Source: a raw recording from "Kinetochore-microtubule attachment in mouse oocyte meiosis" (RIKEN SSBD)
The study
The authors ask how the stability of attachments between kinetochores and spindle microtubules is regulated in space and time during meiosis I in mouse oocytes, and what part Aurora B/C kinases, phosphatase recruitment and bivalent stretching play.

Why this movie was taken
It is one of a set of oocyte recordings in an experiment with AZD1152, an Aurora B/C inhibitor. The archive says the drug was added 3 h after nuclear envelope breakdown, but the frame of addition is not recorded, the stage at the first frame is not stated, and the set may include untreated controls, so this oocyte's treatment is unsure. It is one of two recordings in the session, probably consecutive parts. Left: confocal fluorescence, maximum projection of 17 planes 1.5 µm apart; green, mEGFP-CENP-C (kinetochores); magenta, H2B-mCherry (chromosomes). Right: transmitted light, middle plane only. Microtubules are not labelled. 43 frames, about 5.07 min apart, 0 to 212.7 min; 0.119 µm per pixel, 30 µm field. Depth is lost in the projection; images are smoothed, contrast is fixed, bleaching is uncorrected. Whole-field jumps are probably microscope re-centring.

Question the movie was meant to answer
How do kinetochores and chromosomes change in arrangement and position over time in this oocyte, and does Aurora B/C inhibition, if applied, alter this?

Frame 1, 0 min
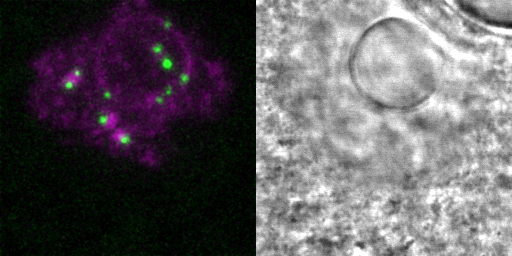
A mouse oocyte enters meiosis I with 20 bivalents, each a pair of homologous chromosomes held together by crossovers and cohesin. Each homologue's two sister kinetochores normally act as one unit, so a bivalent has to attach its two ends to opposite spindle poles. The spindle forms without centrosomes over several hours, and attachments are made, corrected and stabilised as bivalents align and stretch. Aurora B/C kinases destabilise wrong attachments, while phosphatases recruited to kinetochores oppose them. The experiment asks what losing the kinase activity does, although this oocyte's treatment is uncertain.

The oocyte is still at the germinal vesicle stage or just at nuclear envelope breakdown. Its nucleolus is intact, a sharp sphere about 10 µm across, with H2B chromatin ringing it, the "surrounded nucleolus" arrangement known from oocytes competent to resume meiosis. Fainter H2B fills an irregular region around it, probably the nuclear interior, and only a few compact clumps stand out, so condensation looks incomplete. About a dozen CENP-C foci of unequal brightness, many along the nucleolar rim, are far fewer than 40 kinetochores, so centromeres are probably clustered, with some overlap in projection. Nothing is aligned yet. If addition at 3 h after breakdown applies, no drug is present.

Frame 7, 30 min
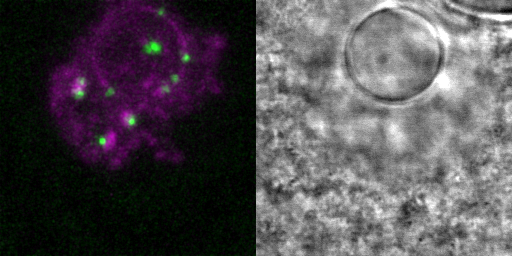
The oocyte is still at the germinal vesicle stage, its envelope probably intact, because its nucleolus is a sharp, 10–11 µm sphere 30 minutes on and H2B chromatin still rings it. In mouse oocytes the nucleolus normally disperses around nuclear envelope breakdown, so the earlier alternative, "just at breakdown", now looks less likely. Whether the oocyte is held in arrest or already on its way out cannot be seen.

Inside the nucleus, chromatin is mobile but not directed. CENP-C foci along the nucleolar rim keep their order, as if tethered there. Two foci over the nucleolus converge until they largely overlap by 25 min, either by sliding on its surface or because projection superimposes them. Two others, each attached to a compact H2B clump, shift about 4 µm relative to each other between 25 and 30 min, while the nearby chromatin outline rounds out. Cytoskeleton-driven agitation of the nucleus, known from other mouse oocytes, probably explains this better than kinetochore–microtubule pulling. Condensation has not clearly advanced, so drug effects cannot yet be judged.

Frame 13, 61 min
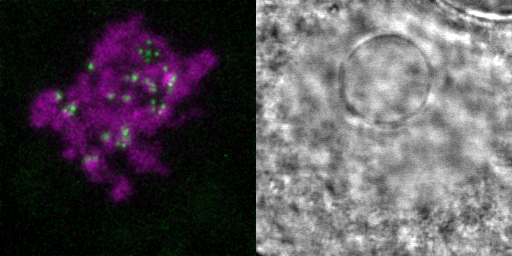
The oocyte is now resuming meiosis: its chromosomes are condensing and their clustered centromeres are coming apart. H2B signal over the chromatin has risen by about a third and drawn into thick lobes with gaps between them, replacing the diffuse nuclear haze and the clear ring around the nucleolus. About a dozen bright CENP-C clusters have become a little over 30 smaller, dimmer foci, approaching the expected 40 kinetochores. One cluster over the nucleolus loosens first, at 41–46 min, and is three foci by 51 min; a second is a spray of separate points by 56 min. Most of the splitting comes after that start, between 51 and 61 min. Rising CDK1 activity and condensin loading probably drive this, resolving shared pericentromeric heterochromatin into individual bivalents.

The nucleolus is still about 10 µm across, though its rim is fainter at 61 min, either from early disassembly or a focus shift. Envelope breakdown is not evident, so spindle pulling is an unlikely cause, and AZD1152 should still be absent if added as described. The two foci reported as converging by 25 min are separate again at 35 min, so that overlap was transient.

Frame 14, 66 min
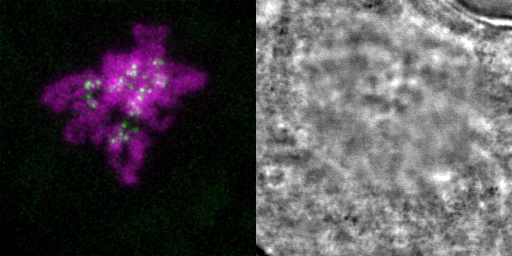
The oocyte has probably just broken down its nuclear envelope, between 61 and 66 min. The nucleolus, intact for an hour, is gone within one interval, leaving mottled, fairly granule-free cytoplasm. A focus shift could hide it, but the chromatin has also reorganised: the chromosome mass has drawn in from about 22 to 19 µm across, and H2B is brighter at its centre.

The chromosomes are now separating into recognisable bodies. Thick arms project outward, one pair forming a loop that could be a single ring-shaped bivalent or two that overlap, while most CENP-C foci, still roughly 30, lie in the interior or at the inner ends of arms. Losing the nucleolar and envelope anchors could let the mass collapse. Early microtubules gathering centromeres inward could add to this, but they are unlabelled, and stable kinetochore attachments are unlikely so soon.

If breakdown is correctly timed, 3 h later is about 241–246 min, after this recording ends, so what follows should be drug-free.

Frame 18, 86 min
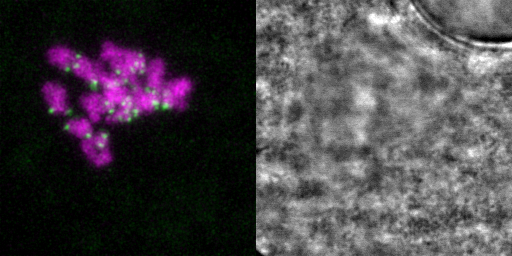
The oocyte is turning its collapsed chromatin into separate, compact bivalents, typical of early prometaphase I. The chromosome mass first draws in from about 19 to 15 µm across by 71 min, then loosens to about 17 µm. Gaps open from 76 min, H2B brightens and the long arms shorten into thick bars and rings, probably through continuing condensin-driven compaction. The nucleolus does not return, supporting envelope breakdown.

The lower projection, with four CENP-C foci at 71–76 min, resolves by 81 min into two bodies with two foci each. One of them is a ring with both foci on one side, so the loop seen at 66 min may have been this bivalent, partly overlapped by the other. By 86 min the other carries foci about 2.7 µm apart at its opposite ends.

Many foci now sit at chromosome edges, but share no axis or plate. A growing microtubule ball, known from other mouse oocytes, could be spreading the bivalents; the unlabelled microtubules leave this untested, and opposite-facing kinetochores alone do not establish biorientation.

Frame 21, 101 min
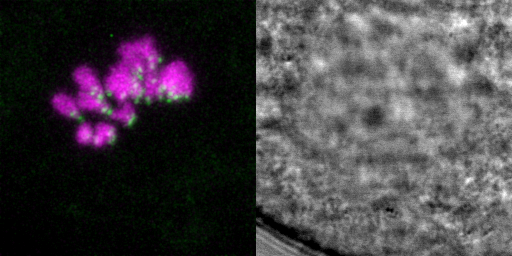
The bivalents are orienting together, with their kinetochores turning toward a shared interior and their arms pointing out. By 96 min many CENP-C foci lie on the inner, lower flank of the mass, and by 101 min a row of them lines the base of the brightest H2B lobe. The chromosomes form a loose arc around this side, with no plate yet.

This supports the microtubule-ball idea. Kinetochores probably contact its surface laterally while plus-end motors or polar-ejection-like forces push arms outward, as described in other mouse oocytes. Microtubules are unlabelled, so this is inferred.

The bivalent with opposite-facing kinetochores keeps its foci about 2.6 µm apart at 91 min, but by 96 min they project much closer together, and by 101 min they are no longer distinct. It has probably rotated, arguing against stable biorientation. Its neighbour keeps both foci on one side through 96 min. Such turnover fits early, labile contacts, probably still drug-free.

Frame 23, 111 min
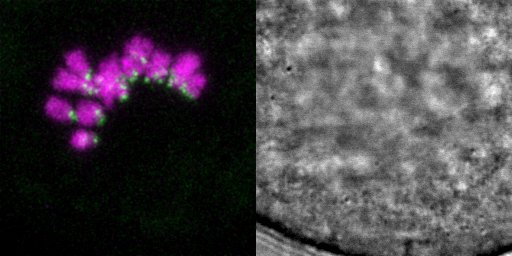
The bivalents are spreading into a curved, single-file array with their kinetochores facing a common, chromosome-free core, the form expected if a microtubule ball is widening beneath them. From 101 to 111 min the arc opens from about 17 to 19 µm across. CENP-C foci scattered through the central lobe shift largely to its inner edge, and a small bivalent that projected into the hollow draws back into the arc. In other mouse oocytes this precedes the prometaphase belt; here it may be part of such a belt, flattened by projection.

The bivalent that once had opposite-facing kinetochores pivots around its neighbour by 106 min and separates from it by 111 min. A CENP-C focus, indistinct at 101 min, now marks its core-facing side, supporting the earlier inference that it rotated. Its neighbour keeps both foci facing inward.

Such one-sided kinetochores, without visible stretching, probably reflect lateral or otherwise unsettled contacts rather than biorientation. About 50 min after presumed breakdown, this probably remains drug-free behaviour.

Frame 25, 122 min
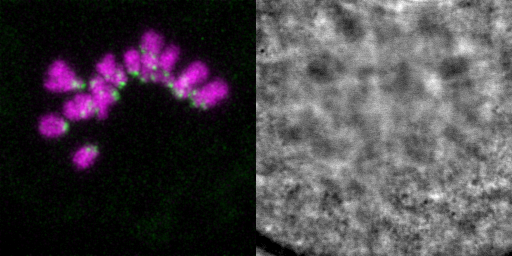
The array of bivalents keeps expanding around its chromosome-free core, with most kinetochores still facing inward. The arc widens from about 19 to 20 and then 22 µm, and its height grows from about 13 to 16 µm, so this is expansion, not just flattening. A growing or elongating microtubule mass could be pushing the bivalents outward, though microtubules remain unlabelled.

The bivalent that earlier rotated moves farther from its nearest neighbour, from about 3 to 6 µm between centres. By 122 min it shows two CENP-C foci less than 1 µm apart at the same core-facing end, strengthening the case against biorientation. At the arc's left shoulder, two neighbouring bodies converge into a tapered mass with its foci at the tip. This could reflect tension on their kinetochores, or overlap.

Several central foci remain away from the inner edge, perhaps because bivalents there face along the viewing axis. No plate or pole-to-pole stretching is evident; at about an hour after presumed breakdown, this is probably still drug-free prometaphase.

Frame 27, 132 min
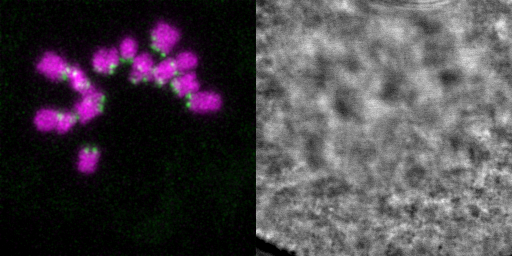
The bivalents are thinning from a crowded arc into more separate, radially pointed bodies, while the array no longer widens. The arc stays about 22 µm across, and its height reaches about 18 µm largely because two bivalents move outward from the central lobe, so the expansion is probably slowing. At 127 min they are two bodies side by side, each with CENP-C toward the core; by 132 min they overlap in one large body, over half as large again as a single bivalent, with a row of foci along its core-facing side. This supports the earlier idea that the lobe was several bivalents overlapping.

On the left, the crowded cluster loosens by 132 min into chains of bodies meeting near the core. One narrow bar there has foci toward both ends, about 2 µm apart, but overlap with its neighbours could produce this. The isolated bivalent swings slightly, yet its two foci, now clearly resolved about 1 µm apart, remain at one end.

Kinetochores probably keep lateral or one-sided contacts with an unlabelled microtubule mass while arms are pushed outward. No plate or clear biorientation is evident.

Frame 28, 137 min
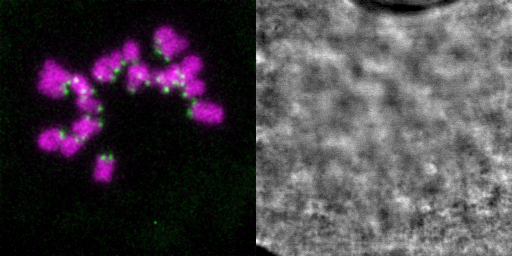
The bivalents keep sorting themselves around the core instead of moving farther from it. The arc is still about 22 µm across and only slightly taller, within what small rotations could produce. This supports the earlier view that expansion is slowing.

On the left, the large core-facing mass resolves into two bodies, each with a CENP-C focus at its inner tip, so at least two bivalents had overlapped there. The lowest group edges away from its upper neighbours, lengthening that limb, while the isolated bivalent shifts more than the array as a whole, about 1–2 µm further beneath the core. Bivalents are probably sliding along the surface of an unlabelled microtubule mass, though rotation of that mass would look similar.

The isolated bivalent keeps both foci about 0.9 µm apart at its core-facing end, a persistent one-sided orientation. The narrow bar still has separated foci but has not stretched, so its biorientation remains unproven. No plate has formed.

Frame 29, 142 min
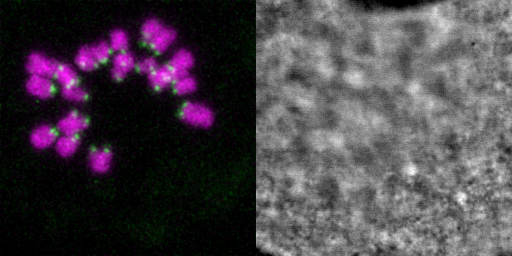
The bivalents are becoming more individually resolved around the core, without moving farther from it: the arc stays about 22 µm across and 18 µm high. On the left, the large upper mass shows a seam, with two bodies side by side, so it held at least two overlapping bivalents; the lower one clearly has CENP-C at its core-facing tip. Below them, a gap opens before a group of three bodies that are now easier to tell apart. Bivalents probably slide along or pivot on an unlabelled microtubule mass.

The isolated bivalent moves about 1 µm coreward relative to the array, and its two foci spread from about 0.9 to 1.6 µm while staying on the same end. Its homologous kinetochores may be starting to be pulled apart, but rotation into the projection plane would look the same.

This inward-facing arc resembles a prometaphase belt seen partly end-on. Stretch along the viewing axis would then be foreshortened, but it would place a bivalent's two foci over the middle of its body. Most foci instead lie about 0.9 µm toward the core, so hidden end-to-end biorientation is unlikely for most bivalents.

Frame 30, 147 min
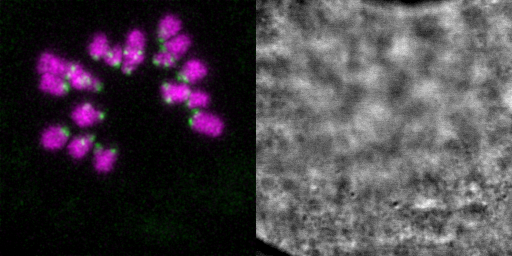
The bivalents are spacing out along the belt-like arc around the core, rather than moving farther from it. The arc is still about 22 µm across and 18–19 µm high, but its clumps now resolve into roughly 17–18 bodies, close to the expected 20 bivalents.

On the right, the overlapping mass separates into three bodies; the innermost has two CENP-C foci about 1.8 µm apart at its core-facing end. A small bivalent joins the upper right pair, opening a gap beside the central ones. On the left, two grouped bivalents move from about 2.8 to 3.8 µm apart, while the isolated bivalent comes about 1 µm closer to its neighbour. These opposing moves suggest sliding along an unlabelled microtubule mass, since simple rotation would not rearrange neighbours this way.

The isolated bivalent's foci stay separated (about 1.8 µm), so the spread was not a one-frame fluctuation. Both still face the core, leaving a slight turn or sideways pulling possible, and biorientation unproven.

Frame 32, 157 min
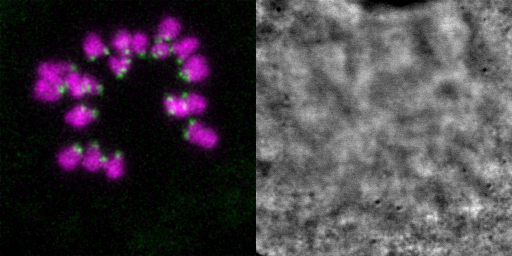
The bivalents are redistributing around the core so that their open arc becomes more nearly a ring, without moving farther out. The array remains about 22 µm across and 19 µm high. On the lower left, three bivalents form a row and shift beneath the core, leaving a gap behind them, while bivalents on the right limb also shift toward the opening. The distance between the two free ends falls steadily from about 13 to 11 µm. This coordinated circumferential movement, at nearly constant size, supports a prometaphase belt seen partly end-on, with bivalents probably sliding along an unlabelled microtubule mass.

At the top, the overlapping column rearranges into two bodies side by side and one projecting into the core, its foci near the inner tip.

The formerly isolated bivalent now touches its neighbour. A focus about 1.8 µm from its other focus lies at their contact and could belong to either, so its inferred kinetochore spread is less certain. Biorientation remains unproven, probably still before any drug.

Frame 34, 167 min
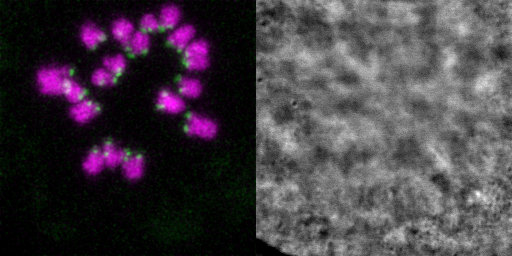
The bivalents keep closing their belt around the core while trading neighbours, which suggests that their kinetochore contacts still let them slide. The three lower bivalents move further beneath the core, widening the gap behind them from about 5 to 6 µm, and the free ends draw in steadily from about 11 to 9 µm. On the left, one bivalent leaves its cluster while another leaves the top group. They converge from about 4 to 2 µm apart, ending side by side with CENP-C at their core-facing edge. Independent partners meeting this way fits sliding along an unlabelled microtubule mass better than rigid rotation.

The array stays about 21–22 µm wide but grows from about 19 to 21 µm tall, so expansion may not have stopped entirely.

The formerly isolated bivalent's two likely foci are about 0.8 µm apart at 162 min and 1.3 µm at 167 min. This weakens the earlier idea that its kinetochores were being progressively pulled apart. No lasting stretch is visible, and foci still lie about 1 µm toward the core from their bivalents' centres, so stretch hidden along the viewing axis is unlikely for most.

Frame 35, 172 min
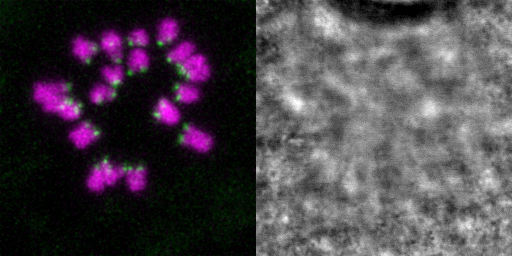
The bivalents are still spreading around the belt instead of moving outward: the array stays about 21 µm wide and high, so the last increase in height did not continue. The lowest bivalent of the left cluster leaves its neighbours, from about 2.5 to 3.6 µm between centres, and moves toward the lower group, narrowing the gap there from about 6 to 5 µm. The free ends also draw in from about 9 to 8.4 µm. At the top, a small bivalent parts from its right-hand partner (about 2.4 to 3.5 µm), while two of the lower three converge. Such independent exchanges again point to kinetochore contacts that permit sliding, probably on an unlabelled microtubule mass.

Several bivalents show two CENP-C foci about 1.2–1.7 µm apart on their core-facing side, with little change and no opposite-end stretching in this plane. That fits lateral contacts; pulling straight along the viewing axis would instead bring the foci over the bodies, and nearly nine in ten rim foci lie to the core side. At about 106–111 min after presumed breakdown, scheduled drug addition remains ahead.

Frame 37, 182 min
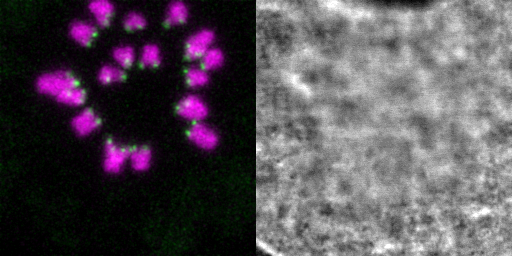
The bivalents are sorting into two tiers at the top of the array. The three nearest the core keep their mutual spacing, while the outer row pulls away: two facing pairs across the tiers part steadily, from about 2.5 to 4.4 µm and 3.7 to 5.8 µm. The outer row also spreads out sideways. Both tiers keep CENP-C toward the core. They probably sit at different depths on a three-dimensional microtubule mass, so the earlier near-ring may be a tilted belt or one not yet gathered into a single band.

On the right, the bivalent projecting into the core moves outward, mostly by 177 min, and lines up with its limb. The opening between the lower group and right limb narrows slowly, from about 8.4 to 7.7 µm.

Inner-tier CENP-C pairs stay about 1.6–1.9 µm apart, so kinetochores show no progressive stretch. One lower bivalent has a focus at a tapered tip by 182 min, suggesting local pulling or overlap. Biorientation remains unproven, probably still before drug.

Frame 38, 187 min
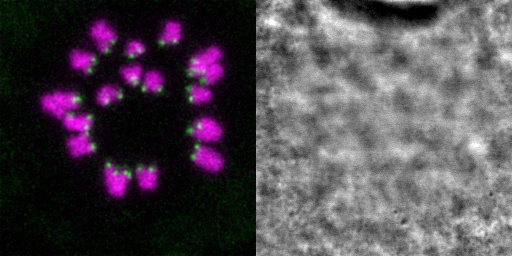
The bivalents are still changing neighbours along the belt, so their kinetochore contacts probably remain labile about two hours after presumed envelope breakdown. On the left, a bivalent that overlapped its outer partner moves away from it (about 2.3 to 3.2 µm between centres) and joins the one below (about 3.6 to 2.7 µm). In the inner tier, the middle bivalent leaves its left neighbour (about 2.6 to 3.7 µm) for its right one. Opposite changes within such small groups fit sliding on an unlabelled microtubule mass better than rigid rotation.

The tiers have stopped moving apart: they stay about 5 µm from each other on average. Only the middle inner bivalent comes clearly nearer the outer row, closing on the small bivalent above it from about 4.1 to 3.0 µm.

The array stays about 21–22 µm wide. Inner-tier CENP-C pairs still face the core, about 1.8–1.9 µm apart, showing neither progressive stretching nor biorientation in projection. Drug should still be absent.

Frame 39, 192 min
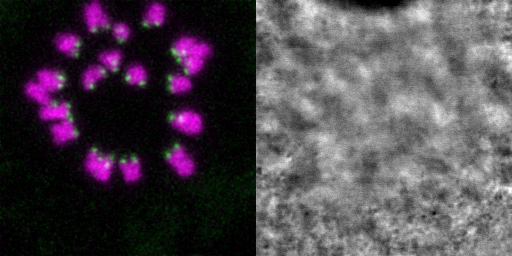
The bivalents are closing the remaining gap in the belt, mainly because one of them leaves its neighbour. The lowest bivalent of the right limb moves from about 3.4 to 4.6 µm from the one above and from about 7.5 to 6.0 µm from the lower group, the largest recent narrowing of that opening. Both its CENP-C foci still face the core, as if it slides with its kinetochores on an unlabelled microtubule mass.

In the inner tier, the middle bivalent swings back to its left neighbour (about 3.6 to 2.8 µm) and away from its right one (2.6 to 3.6 µm). The partner change I reported at 187 min was therefore back-and-forth motion, which still fits labile contacts.

The left inner bivalent has curved, with foci near its two ends about 2.2 µm apart, up from 1.7. This could be early pulling or just a turn; one frame cannot decide. The other inner pair stays near 1.8 µm, so there is no general stretching. The drug is probably still absent.

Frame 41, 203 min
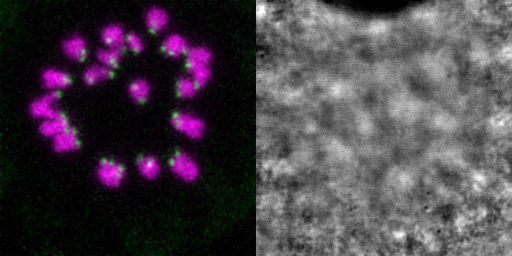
The bivalents are breaking up the inner tier, which argues against it being a stable second layer. Its middle member rejoins the outer row, closing on the bivalent above from about 5.3 to 2.6 µm, while the right one moves alone over the core, 3.4 to 5.3 µm from the middle one. It probably slides across the near or far face of an unlabelled microtubule mass, or into the interior of the belt. Its CENP-C foci, formerly both core-facing, now lie on roughly opposite sides but no farther apart (about 1.8 µm), which could be tumbling or a first step toward biorientation.

The left inner bivalent straightens into a bar, its foci widening from 2.2 to 2.6 µm, so the widening noted at 192 min persists. A small outer-row bivalent narrows too: from 198 min it is a thin bar with a focus toward each end, their spacing up from about 1.2 to 1.7 µm. In other mouse oocytes, bivalents reaching the inner region of the spindle equator stretch earlier than those left on its rim (PMC12457643), so this may be early bipolar pulling, though turning remains possible.

Elsewhere, the outermost left bivalent leaves its upper partner and enters the row, with CENP-C now facing the core. The lower opening shrinks steadily from 6.0 to 4.1 µm, but the lower left gap widens, so bivalents are redistributing, probably still drug-free.

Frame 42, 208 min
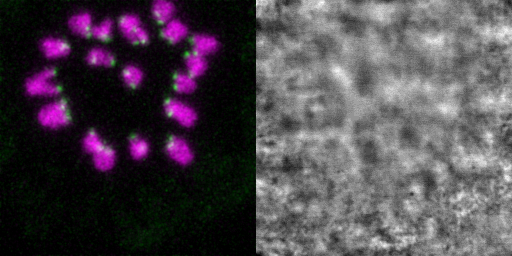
The bivalents are still moving individually, now on top of a small common rotation. Most neighbours turn together by roughly 5°, so the unlabelled microtubule mass, or the whole oocyte, probably rotated. Rotation alone cannot explain one former inner-tier bivalent leaving its inner partner (about 2.4 to 3.1 µm between centres) and closing on an outer-row one (4.0 to 2.7 µm). This continues the inner tier's break-up and fits labile contacts.

At the lower left, a compact body with several CENP-C foci opens into two, each with CENP-C, so it was probably two overlapping bivalents.

The left inner bivalent's foci draw back from about 2.6 to 2.3 µm as it tilts, which weakens the case for progressive pulling. They are still farther apart than the 1.8–1.9 µm they held before 192 min, so weak or fluctuating tension remains possible. The bivalent over the core keeps roughly opposite foci just under 2 µm apart: its orientation persists, but without stretching. The lower opening rewidens from 4.1 to 4.9 µm, so its closure was not irreversible. Behaviour is probably still drug-free prometaphase.

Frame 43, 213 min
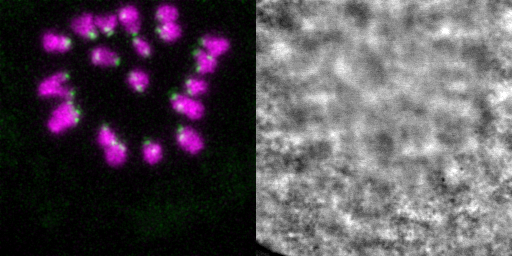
The bivalents are still changing places late in prometaphase. At the top of the belt, what looked like one elongated body opens into two bivalents about 3.8 µm apart. The smaller lies toward the core as a narrow bar with CENP-C foci toward both ends, about 1.8 µm apart. It is probably the small bar seen at 198–203 min, briefly overlapped by its partner, so its end-to-end orientation seems to last, though this is not proven biorientation. About 19 bodies are now distinguishable, near the expected 20.

On the right limb, two bivalents converge (about 3.4 to 2.5 µm) while the gap above them widens, more than the small common rotation explains. This fits labile contacts on an unlabelled microtubule mass. Of the two bivalents over the core, the left keeps foci at its two ends, about 2.4 µm apart; the other's stay separated by under 2 µm. All three inner bivalents thus show separated foci, while most on the rim still face inward. The pattern fits an earlier start of bipolar pulling inside the belt, reported in other mouse oocytes (PMC12457643), but only the left and the small one have widened, and only slightly.

The recording ends about 150 min after presumed breakdown, without a plate or anaphase. That is not unusual: a stable bipolar spindle took 3.4 ± 1.3 h from breakdown in control mouse oocytes (PMC7253481). Scheduled drug addition would come later, so this part probably gives a pre-treatment baseline and cannot test Aurora B/C inhibition.

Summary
In meiosis I, bivalents must attach their homologous kinetochores to opposite poles of a spindle built without centrosomes. This oocyte began at the germinal vesicle stage, with clustered centromeres around an intact nucleolus (0–30 min). Chromosomes then condensed, and about a dozen CENP-C clusters became a little over 30 foci, mostly between 51 and 61 min. The nucleolus vanished between 61 and 66 min, marking probable nuclear envelope breakdown. The chromatin contracted from about 22 to 15 µm across by 71 min, then separated into compact bivalents.

From 96–111 min, kinetochores turned toward a shared interior while arms pointed outward. The array widened to about 22 µm by 122 min, then changed little in width while bivalents spread into an incomplete ring, probably a prometaphase belt seen partly end-on. Bivalents exchanged neighbours until 213 min, when about 19 bodies were distinguishable. Such exchange probably reflects sliding on an unlabelled microtubule mass through lateral, labile contacts. From about 192 min, three bivalents came to carry separated, roughly opposite foci, and ended inside the ring; two of them widened slightly. No plate or anaphase appeared.

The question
The movie answers this partly. It clearly shows rearrangement: perinucleolar clusters (0 min), an arc with inward-facing kinetochores (101 min), a wider array of individual bivalents (142 min), a near-ring with some bivalents nearer its core (182 min), and an incomplete ring with three inner bivalents carrying separated kinetochores (213 min).

Most rim bivalents are probably not yet bioriented. Their foci lie about 1 µm toward the core, whereas in other recordings of this set, which open with kinetochores toward opposite ends of many bivalents, foci lie near the bodies' centres on average when a ring is seen face-on. Attachment itself remains unresolved, because microtubules are unlabelled.

The movie does not test Aurora B/C inhibition. If breakdown was at 61–66 min and addition followed the archive's schedule, drug would arrive at 241–246 min, after this part ends. The lack of a plate at about 150 min after breakdown is not unusual, since a stable bipolar spindle took 3.4 ± 1.3 h in control mouse oocytes (PMC7253481). Treatment is unknown, so this is probably a baseline.

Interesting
1. Centromere clusters came apart before the nucleolus disappeared (41–61 min). Condensation may separate centromeres without spindle pulling. The order is clear, the cause only moderately likely. Inhibiting condensin or CDK1, or adding nocodazole, while imaging an envelope marker would test this.

2. Bivalents kept trading neighbours after the array stopped widening, most with kinetochores still facing the core. Congression to a belt and exchange along it may therefore be separable from biorientation. I am confident of the exchange, less so of sliding. Three-dimensional tracking with labelled microtubules, cold-stable attachment assays and Kid or CENP-E disruption would help.

3. The three inner bivalents went from core-facing to separated or opposite foci between 192 and 213 min. In one the spacing rose from about 1.9 to 2.4 µm, in a small one from about 1.2 to 1.8 µm; the third did not widen. Bivalents in the inner spindle equator are known to stretch before those on the rim (PMC12457643), so this may be where biorientation starts. Tumbling or a changed viewing angle could also contribute; confidence is low to moderate. Faster volumetric imaging with labelled microtubules and poles could measure inter-kinetochore distance and orientation relative to the spindle axis.

